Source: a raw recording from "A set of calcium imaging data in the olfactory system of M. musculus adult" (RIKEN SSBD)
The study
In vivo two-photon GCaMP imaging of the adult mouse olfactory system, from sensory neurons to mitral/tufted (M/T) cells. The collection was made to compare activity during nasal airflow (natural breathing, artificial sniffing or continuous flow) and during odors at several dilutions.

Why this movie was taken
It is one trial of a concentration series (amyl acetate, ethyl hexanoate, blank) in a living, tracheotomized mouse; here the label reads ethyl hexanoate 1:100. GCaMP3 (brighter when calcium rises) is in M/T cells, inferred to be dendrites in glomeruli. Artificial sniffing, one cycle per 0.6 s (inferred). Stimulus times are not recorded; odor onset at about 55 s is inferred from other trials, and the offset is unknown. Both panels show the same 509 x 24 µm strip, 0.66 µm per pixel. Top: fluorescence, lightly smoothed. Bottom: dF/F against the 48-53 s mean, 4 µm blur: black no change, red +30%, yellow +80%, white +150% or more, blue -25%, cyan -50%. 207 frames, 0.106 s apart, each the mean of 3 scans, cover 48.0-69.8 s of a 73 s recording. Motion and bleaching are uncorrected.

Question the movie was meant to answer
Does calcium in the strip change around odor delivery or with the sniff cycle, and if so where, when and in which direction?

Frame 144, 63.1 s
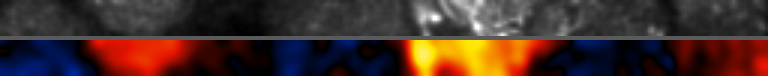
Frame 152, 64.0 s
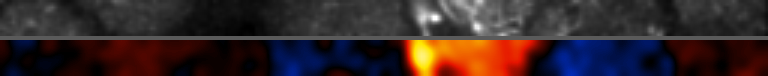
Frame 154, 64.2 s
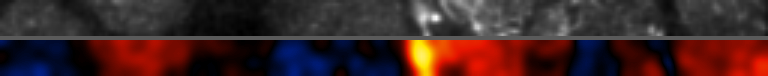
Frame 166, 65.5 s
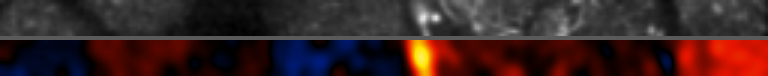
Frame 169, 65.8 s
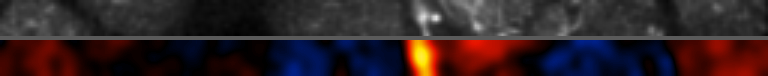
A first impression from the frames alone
The second tuft's sniff phase slips from in-phase to opposed as its odor response fades. Seen: the tuft peaks on time through 61.2 s, then late at 62.1 and 62.7 s. By 64.5, 65.1 and 65.8 s it peaks half a cycle after the far glomerulus. The slip begins while its calcium is still about 70% above the mean. Its pre-odor rhythm was only 1-2% and nearly in phase, so the slip is not simply the airflow rhythm returning. Known: M/T and sensory responses usually start later in the sniff as odor concentration falls. Inference: odor may be washing out over several sniffs, so that falling concentration is read as growing latency within each sniff. Inhibition locked to the other glomeruli is the main alternative.

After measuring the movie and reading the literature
One odor-driven rhythm slips half a sniff
In one recording from a mouse's smell center, a cluster of nerve branches that pulses with each artificial sniff began, as its response to a strong odor ended, to pulse later and later until it fell between the pulses of its neighbors, and it stayed there for the last seconds of the movie.

Two limits come first. The half-cycle slip after odor occurs in 1 of 21 measurable odor region-trials, from one mouse and one strip without an exact repeat. The tests that would name its cause (airflow, odor at the nose, sensory-input imaging) cannot be run here.

With each artificial sniff, calcium in mitral/tufted dendrites rises and falls. In this tuft the resting rhythm is 2.6%, 0.10 cycle later than neighboring neuropil. Ethyl hexanoate 1:100 raises it to 20% and advances it to -0.10, where it stays until 61 s. It then falls behind: +0.20 at 62.2 s, +0.37 at 64.0 s, about half a cycle from 65.5 s, while neuropil and far glomerulus keep time. Mean calcium is still 105% above baseline when this begins. The slip fills the tuft and stops at its edge. Blank scatter is 0.02 cycle or less. Decay, baseline and window choice do not produce it. The averaging of three scans, smoothing and lack of motion correction act on all regions alike, so they cannot move one against the rest. The excerpt ends at 69.8 s, so recovery is unseen.

The first reader read this as falling concentration expressed as latency. Its timing fits odor removal, but threefold dilution delays this tuft by only 32 ms and ninefold dilution of amyl acetate shifts two regions by 2-4 ms, against about 350 ms. After the weaker 1:300 odor the tuft slips 0.14-0.20 cycle and returns.

Three of 21 odor region-trials, against 0 of 6 blank regions, end more than 0.3 cycle from rest: this tuft, and neuropil and far glomerulus in amyl acetate 1:300. All three are at the stronger dilutions (3 of 10, against 0 of 11 at the weaker). But the neuropil moved mostly during odor, and the far glomerulus ended only 0.17 cycle earlier than its odor phase. Smaller departures (0.15-0.24) occur at 1:2700. The tuft itself stays raised after amyl acetate without inverting.

My preferred inference, about 35%, is that lingering odor drive is lowered by each pulse of clean air. Inhibition from in-phase neighbors (about 22%) predicts deeper antiphase as neighbors grow; instead it shrinks, and cycle-by-cycle coupling is absent or opposite. Sensory adaptation (about 22%) remains open.

The record does not mention this. The probable source paper, Iwata and colleagues 2017, could not be opened. The nearest paper opened, PMC4672005, reports delays of a few to about 24 ms with dilution or adaptation, during odor. What remains new is a single large post-odor slip.

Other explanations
1. Inhibition locked to in-phase neighbors, about 22%. FOR: T opposes adjacent N in this movie and N opposes adjacent T in amyl acetate 1:300; N there slips during odor; its cycle amplitude is not positively tied to T. AGAINST: if neighbors carve T's rhythm, it should deepen as they grow; instead T's amplitude fell (0.098 to 0.041) while N and F grew (raw rho -0.68 and -0.60, n = 10 cycles); detrended rho was +0.39 and -0.28, neither significant. In amyl acetate 1:300 the detrended rho was -0.66 for N and -0.55 for F against T (n = 12), opposite to the prediction. T's falling mean confounds this, so it is weakened, not excluded.

2. Falling concentration read as growing latency (first reader), about 13%. FOR: T at 1:300 is 32 ms later than at 1:100, and 1:300 slips briefly at offset. AGAINST: a 9-fold amyl acetate dilution shifts T by 2 ms and F by 4 ms; the larger slip follows the higher dose; antiphase persists after the mean returns to baseline. Much lower concentrations were not tested.

3. Adapted sensory neurons or a changed airflow response of T, about 22%. FOR: antiphase lasts to 69.8 s when mean dF/F is about 0.01; G1 sits at +0.5 without odor in all movies. AGAINST: T at 1:300, equally strongly driven for 6 s, returns near its resting phase.

4. Motion, bleaching, fitting, averaging or display, under 3%: neighbors steady, limits sharp, fits robust.

5. Simple return of the pre-odor airflow rhythm, under 3%: that is at +0.10.

A simple crossfade between two fixed phases is disfavored: it would shrink amplitude to about 2% midway; observed minimum there is about 10%. A third component could hide one. About 5% left for causes not considered.

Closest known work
Nearest: PMC4672005 (opened in passages): mitral/tufted spikes in awake mice are delayed with lower concentration or adaptation. Same: timing within the sniff moves with concentration and over sniffs. Differs: medians are 2.9 and 4.1 ms (about 15-24 ms for sharp responses after adaptation), measured during odor. Left as new: a shift of about 330-350 ms, at and after odor offset, in one glomerulus.

PMC7378796 (opened in passages): sniff-locking of inputs and mitral/tufted cells, odor-evoked phase shift in putative mitral cells; cites Iwata 2017. Same: phase of sniff-locked calcium. Differs: passages read show no post-odor inversion.

PMC6597857 (opened, one Methods passage matched; abstract): artificial inhalation and calcium imaging across cell types. Differs: single inhalations; no post-odor or antiphase result matched.

PMC6397952 (opened in passages): responses to concentration decrements between sniffs; differs: spike count, not phase.

PMC6325545 (opened in passages): fluid-dynamic account of sniff-dependent latency during odor; no post-odor inversion seen.

PMC9008203 (opened in passages): review of inhalation versus exhalation signaling; no such measurement seen.

PMC13116878 (opened in passages): cites airflow-driven glomerular activity; no odor-offset phase.

PMC4208450 (opened, no match): retronasal odor input.

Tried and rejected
Baseline-decay artefact: rejected by simulation, three baselines, three windows. Two-phase crossfade: simulated amplitude dip not seen. Global clock slip: N, F and G2 keep their post-odor phase within 0.04 cycle of rest. Contamination: T's antiphase cannot be positive bleed-through from in-phase N, and stops at the tuft edge. Sniff-locked motion: negligible. Resting rhythm returning: wrong phase. Universal result of prolonged calcium: rejected by T in both amyl acetate trials. Dose-latency rule: steady shifts only 2-32 ms. My first claim that F in amyl acetate 1:300 repeats the slip: withdrawn; relative to its odor phase it moves 0.17 cycle earlier. Neighbor-amplitude coupling expected from lateral inhibition: not found, in part opposite. Also against a simple strong-dose rule: smaller lasting departures occur at amyl acetate 1:2700 (region A -0.24, F -0.21, T -0.15).

